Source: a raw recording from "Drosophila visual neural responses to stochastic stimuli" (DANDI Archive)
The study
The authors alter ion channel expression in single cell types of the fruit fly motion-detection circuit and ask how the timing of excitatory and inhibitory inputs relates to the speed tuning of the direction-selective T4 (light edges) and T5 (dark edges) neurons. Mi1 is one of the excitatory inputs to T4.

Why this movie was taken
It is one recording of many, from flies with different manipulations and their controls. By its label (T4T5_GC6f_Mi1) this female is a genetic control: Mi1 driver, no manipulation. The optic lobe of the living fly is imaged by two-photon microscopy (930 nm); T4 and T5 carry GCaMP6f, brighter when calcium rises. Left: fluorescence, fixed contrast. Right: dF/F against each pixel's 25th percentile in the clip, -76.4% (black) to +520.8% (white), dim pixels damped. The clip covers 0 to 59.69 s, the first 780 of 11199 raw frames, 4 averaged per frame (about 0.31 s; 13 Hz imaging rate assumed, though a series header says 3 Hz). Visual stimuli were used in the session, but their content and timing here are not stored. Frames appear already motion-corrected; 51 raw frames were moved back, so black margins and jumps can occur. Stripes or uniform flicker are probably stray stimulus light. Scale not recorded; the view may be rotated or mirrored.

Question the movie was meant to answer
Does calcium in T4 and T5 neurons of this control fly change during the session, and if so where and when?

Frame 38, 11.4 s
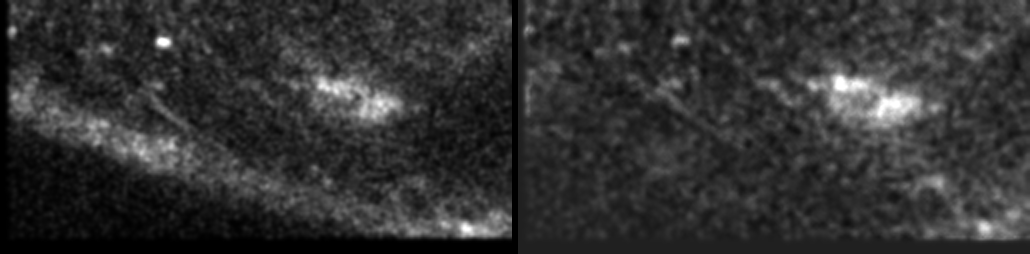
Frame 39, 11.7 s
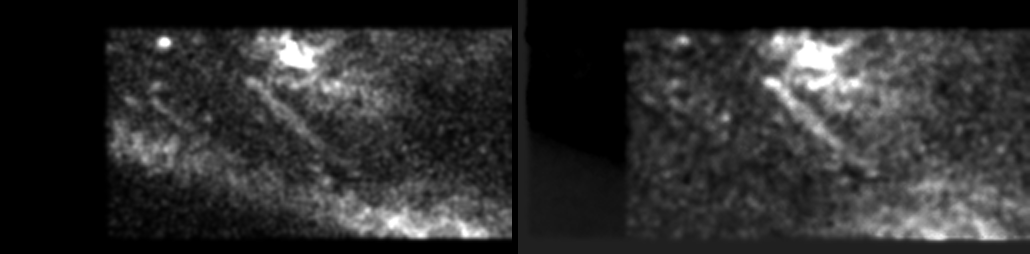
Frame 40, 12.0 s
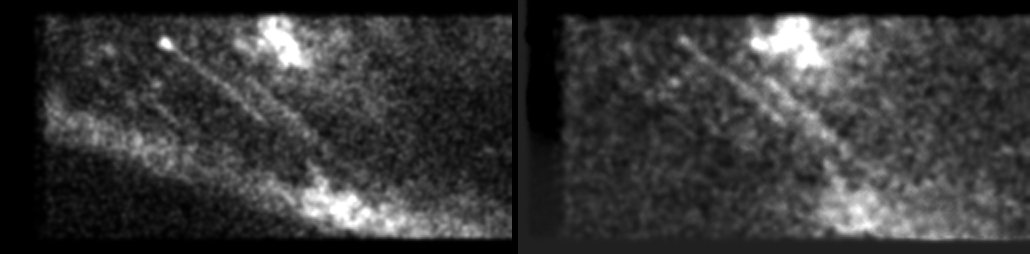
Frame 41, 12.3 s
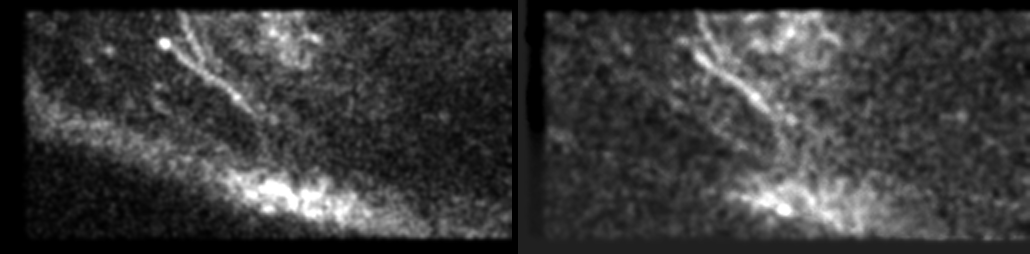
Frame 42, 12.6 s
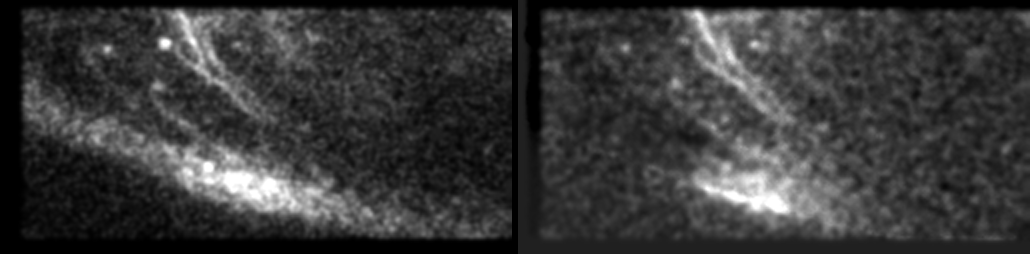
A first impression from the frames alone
Arbors in almost the same place respond during waves of opposite order. Seen: the patch at 11.4 s and the soft patch at 35.1 s lie in nearly the same tissue position though the waves run in opposite orders, and clusters nearer the spot's side overlap at 12.0, 23.7 and 34.5 s. Established: T4 and T5 terminals are sorted by preferred direction into four lobula plate layers, so a single layer should prefer one direction. Inference: two adjacent, oppositely tuned layers may lie side by side here, with small offsets between patches marking the layer boundary; or the edges may move roughly orthogonal to the preference of one layer; or the structures may not be direction-sorted terminals. The notes propose terminals but do not address the direction conflict.

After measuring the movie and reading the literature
Opposite motion waves mostly light neighbouring terminal strips
In this fly and three of five others, waves of opposite order mostly light two side-by-side strips of nerve endings, as the known direction-sorted layers of the fly lobula plate predict, although one of this fly's waves lit both strips.

The test that would settle this, a direction index over many trials against a stimulus log, cannot be run: no log is stored and each condition occurs once. What follows is a match to known anatomy.

Arbors away from the dendrite band brighten in sequence, right to left at 12, 24 and 59 s and left to right at 34 and 47 s. The first reader thought nearly the same tissue answered both orders, and suggested two adjacent, oppositely tuned layers as one option.

The reversal is real. 'The same place' is only partly right. At two of five stations along the track, all three right-to-left events lie to one side of both left-to-right events; at the innermost station there is no such offset, and two are ambiguous for one event. The strongest pixels at 24 and 47 s do not overlap at all, while those at 12 and 24 s share 0.55. Against this, the 34 s event lights both strips about equally (278 and 252 units) and its map resembles 12 s (0.65) more than 47 s (0.32). The soft patch at 35.1 s belongs to that shared response.

Could processing have made the offset? Averaging four frames smears the wave along its track rather than across it. Some displaced frames had been re-shifted, but an unshifted one (f154) shows the displacement and a shifted one (f78) does not. Baseline tissue registers within 2-4 pixels, and although the bright spot fades threefold, the last event returns to the first side. Brief axial shifts remain possible, and the excerpt supplies only one cycle.

Three of five other movies show two clear strips, one per order. One, with Mi4 blocked, is marginal. One, rec_15982335, goes against: its maps group by whether the band is active.

Two adjacent horizontal-motion layers explain this best. The band's silence at 24 and 47 s suggests dark edges, seen by T5, with T4 dendrites in the band; the brighter empty corner before those events fits a bright screen. Polarity, cell type and layer identity are inferred. Why the 34 s event reaches both strips is untested: non-preferred response, blur and mixed terminals all fit.

Such layers are established: layer 1 front-to-back, layer 2 back-to-front (PMC5582866), with T4 and T5 terminals sharing them (PMC8769539; PMC7069908). The source paper could not be opened. A possible weaker separation for light edges holds in both strips in two of six movies only. I score the finding low.

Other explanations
1. One layer responding non-selectively, or edges orthogonal to its preference (0.08). For: E3 drives both strips; E1/E3 0.65; rec_15982335. Against: in E4 the right-to-left strip gives 48, against 459 in E2 (masks drawn from those same events, so biased upward); with masks drawn from E1/E3 instead, that strip still gives 395 in E2 and 43 in E4; 3 of 5 flies separate clearly.
2. Misregistration, re-shifted raw frames or axial drift (0.04). For: in E3 the displaced response is seen in margin-shifted frames (113, 114), and the unshifted f115 lies on the right-to-left strip; the spot fades threefold. Against: unshifted f154 (E4) peaks at y=79 while unshifted f38 and f77 peak at 105-110, and shifted f78 stays at 112; baseline tissue registers within 2-4 px; E5 returns to the first side after the fade; other flies, with no re-shifted frames in their record, show the strips. Event-time axial shifts cannot be excluded.
3. Structures are not terminals (0.03). Against: thin neurites run between them and the active band, and in clear flies they form columnar strips.
Within the layer explanation, the shared E3 response may be a non-preferred T4 response, blur or interdigitating layers. In the 3 clear flies the right-to-left strip is also partly active in E3 (98 against 231, 102 against 310, 113 against 272 in E1) and peaks one frame (0.3 s) after the other strip.

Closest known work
PMC8769539 (opened) is nearest: GCaMP6f in T4/T5 axon terminals, ON and OFF edges in eight directions; layer A front-to-back and layer B back-to-front on average, with planes showing mainly A and B. Same: two oppositely tuned horizontal-motion layers, shared by T4 and T5. Differs: known stimuli, single-terminal units, 14 flies.
PMC7069908 (opened): review of Maisak et al. 2013, a different direction in each layer; T4 for ON, T5 for OFF edges; opposite directions in adjacent layers.
PMC5582866 (opened): states layer 1 front-to-back, layer 2 back-to-front.
PMC5047565 (opened): direction-specific lobula plate sublayers; diagonal motion activates parts of two. Differs: gratings, GCaMP5.
Nothing is left as new beyond an unexplained shared response in E3, one trial.

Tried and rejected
A map centroid over the whole arbor region mixed neurites with terminals; replaced by cross-track profiles and exclusive masks. A first profile pooled over x 355-405 overstated a uniform offset of 25-35 px; five separate stations with noise resampling show it is clear for all events at two. Masks scored on the event that drew them are biased, so cross-polarity masks were run. E5 is no full repeat of E1 because the clip ends mid-event. Spot fading prompted a drift test. A stray correction to an earlier draft: the 0.3 s lag in E3 is in 3 of 3 clear flies, not 2.

